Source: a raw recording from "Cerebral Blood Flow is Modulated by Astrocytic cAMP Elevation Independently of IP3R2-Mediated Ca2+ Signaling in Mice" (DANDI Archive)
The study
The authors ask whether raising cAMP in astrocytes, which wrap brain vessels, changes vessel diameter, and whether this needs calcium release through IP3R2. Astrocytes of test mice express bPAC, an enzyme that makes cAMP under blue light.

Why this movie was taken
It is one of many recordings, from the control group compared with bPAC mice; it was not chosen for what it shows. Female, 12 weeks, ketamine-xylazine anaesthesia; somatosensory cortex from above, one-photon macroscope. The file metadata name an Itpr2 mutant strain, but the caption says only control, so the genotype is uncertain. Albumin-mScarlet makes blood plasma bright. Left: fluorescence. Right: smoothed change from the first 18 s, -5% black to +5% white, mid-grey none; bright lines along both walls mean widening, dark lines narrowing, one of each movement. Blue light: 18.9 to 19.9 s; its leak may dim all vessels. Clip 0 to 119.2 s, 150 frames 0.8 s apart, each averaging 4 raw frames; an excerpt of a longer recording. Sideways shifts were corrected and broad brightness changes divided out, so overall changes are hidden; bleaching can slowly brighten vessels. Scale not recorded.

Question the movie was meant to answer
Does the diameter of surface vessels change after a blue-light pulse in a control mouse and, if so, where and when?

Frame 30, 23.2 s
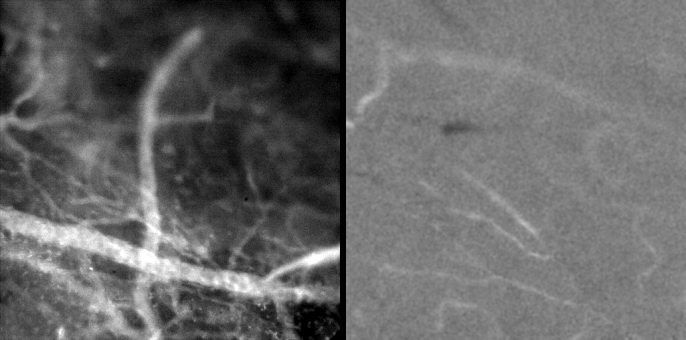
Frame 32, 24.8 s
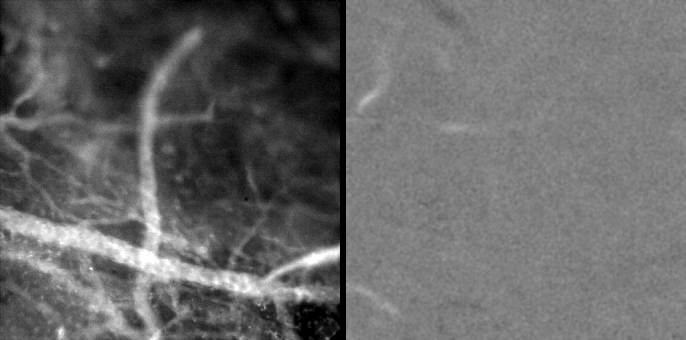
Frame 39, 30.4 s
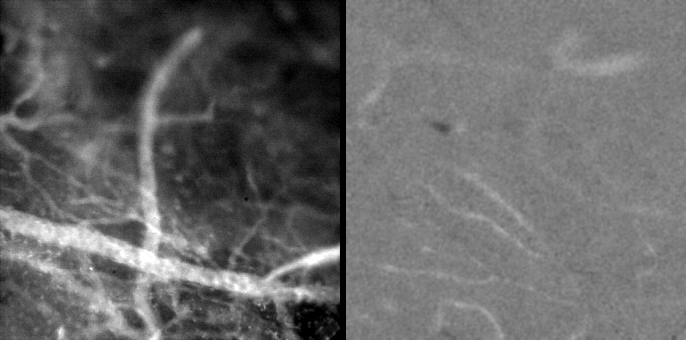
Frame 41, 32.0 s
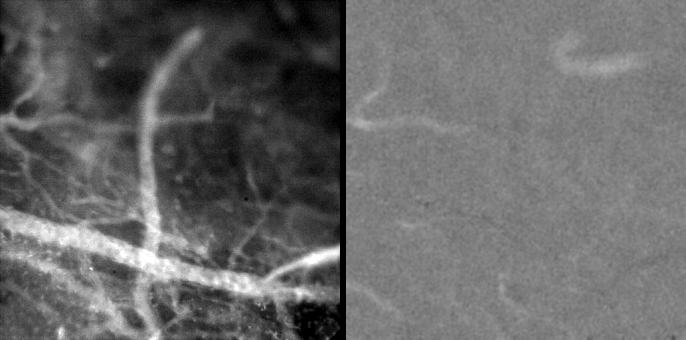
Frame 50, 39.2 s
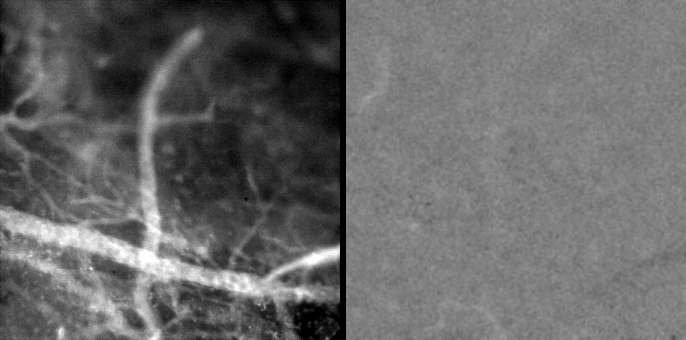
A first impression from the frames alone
One fixed stretch of a thin branch repeatedly loses plasma signal while its neighbours gain it. Seen: at 23.2, 30.4, 42.4-44.0, 57.6-58.4 and 68.0-68.8 s nearly the same short stretch turns low while the upper band, oblique vessels or curved branch turn high. It is normal or high again within about 1-2 s. The low stretch lengthens and shortens but stays centred on one place, whereas a simple passing slug should travel. Known: red cells displace labelled plasma and split unevenly at branch points. Inference: a fixed inlet there (for example a small ascending vessel) may inject red-cell-rich blood during each event, or cells may aggregate or pause there. A brief local collapse or a local tilt in depth could also be fixed in place. The fixed position weakens my earlier idea that red-cell-rich blood is simply sent along the whole branch.

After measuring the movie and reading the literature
Small brain vessel repeatedly loses its plasma glow
In one anaesthetised mouse, one stretch of a small brain-surface vessel lost its plasma glow for about one to three seconds in 10 of 10 inspected events from two recordings while at least one neighbouring vessel brightened, probably because its red-cell content changed for a moment, though the cause was not tested.

Not tested first: the cause. No red cells were labelled, frames are 0.8 s averages, and no breathing, heartbeat or depth data exist. The first reader's fixed inlet can be neither shown nor excluded.

What is seen: a middle stretch of one thin branch dims in 5 events in the main movie, 3 of them passing -3 robust SD for the whole stretch (down to -2.04%). An unguided search gives 12 frames, 10 of which overlap at one pixel on this branch. At least one neighbour brightened in 5 of 5 events, though not always the same one. In the only other recording of this mouse, the same branch dims in 5 events, again with a neighbour bright in each, the first before the blue light. So 10 of 10 events in two recordings of one mouse; the claim goes no wider.

Processing: broad brightness was divided out, so a change shared by the whole field is hidden, and relative dimming of one vessel could be affected by that step. It cannot readily make one thin stretch dark while neighbours turn bright and large vessels stay unchanged. Averaging four raw frames can blur a moving slug into a stretch that looks still; this is the main weakness. The excerpt leaves only 119 s. Focus probably hides part of the branch: the sister movie, focused elsewhere, shows more of it darkening. Alignment and sharpness were steady.

'Fixed' is too strong. The dark centroid drifts left at the end of 9 of 9 multi-frame events, by 1-14 px per frame, far less than ordinary patterns (broad peak near 50). Nearly pinned is fair.

Plasma is displaced by red cells, so I infer a brief rise in red-cell content in a small venule with several feeders, about 50%. Onset at a visible junction holds in 5 of 5 sister events but only 3 of 5 main events. Slowing or backflow (28%) is supported by rightward onset in the sister movie (5 of 5), not in the main movie (0 of 4). These disagree, so neither is settled.

Other mice: a weaker similar pattern in 1 of 4, undecidable in 1, absent in 2.

The nearest paper opened, PMC6750893, establishes uneven and fluctuating red-cell sharing at cortical junctions. What remains is a recurrent, seconds-long case in one surface vessel, coordinated with neighbours. I did not find it in print, but the search was short and the source paper was not readable. Its practical value is modest: plasma brightness along a small vessel can change for a few seconds in the absence of any demonstrated diameter change. High-speed imaging with labelled red cells would decide.

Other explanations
1. Slowed or reversed flow, 28%. For: slow centroid drift compared with ordinary patterns; in the sister movie the centroid first moves right in 5 of 5 events (96-124, 95-105, 97-106, 81-91, 106-123). Against: in the main movie no event shows a clear rightward move (0 of 4 testable; 112-113 once is flat). The right dark edge widened in 8 of 9 multi-frame events (3 of 4 main, 5 of 5 sister), but the left edge widened too in several, so growth of depth over a threshold could look the same.
2. Simple travelling slug, 12%. For: final leftward drift in 9 of 9 multi-frame events (4 main, 5 sister). Against: drift of about 1-14 px per frame against about 50, and onset in the middle.
3. Local narrowing, 5%. Against: fast recovery with overshoot and linked neighbours. Width could not be measured.
4. Motion, focus or processing, 4%. Against: a check checks, large vessels unchanged, repeat in a second recording. Focus probably limits which part is visible.
5. Blue light, 1%. Against: the sister movie's first event precedes it.

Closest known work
PMC6750893 (opened, passages) is nearest. Same: red cells divide unequally at cortical junctions, giving uneven and fluctuating red-cell content and flow. Differs: capillaries, two-photon imaging and simulation, mainly time-averaged. Left as new: recurring, seconds-long dark events in the same surface-vessel stretch with neighbours brightening, seen in two recordings of one mouse.
PMC7571285 (opened, passages): converging red-cell streams give uneven distributions in artificial channels; no such events in passages read.
PMC10487464 (opened, passages): related earlier work, Alb-mScarlet plasma label through thinned skull, arteriole diameter; no such events in passages read.
Not opened, search openings only: PMC6277127, PMC4552763, PMC13351919.

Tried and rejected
Rejected as main cause: motion, focus, duplicates, saturation; light response (pre-light event).
Not run because impossible here: raw-rate kymograph, red-cell count, depth stack, breathing/heart timing. Large-vessel diameter was not measured.
Results against my reading: in the main movie 2 of 5 onsets are not at x 95 and 0 of 4 show clear rightward movement; curved branch brightens in only 1 of 10 events; upper band misses 2 of 10; oblique vessel misses 4 of 10; non-event windows also reach the neighbour criterion (upper 17% main, 9% sister); sister movie's most recurrent dark spot is another vessel; two of four other mice show nothing; rec_16130168 triggers the detector in 135 of 142 frames. Lag peak is broad, so no firm speed. In the sister movie the whole-stretch 3-SD test passes in only 3 of 5 events.
Corrected from the first version: 'repeats 5 of 5', the firm right-edge-advance argument, and the stated shared systemic trigger, which is only a guess.

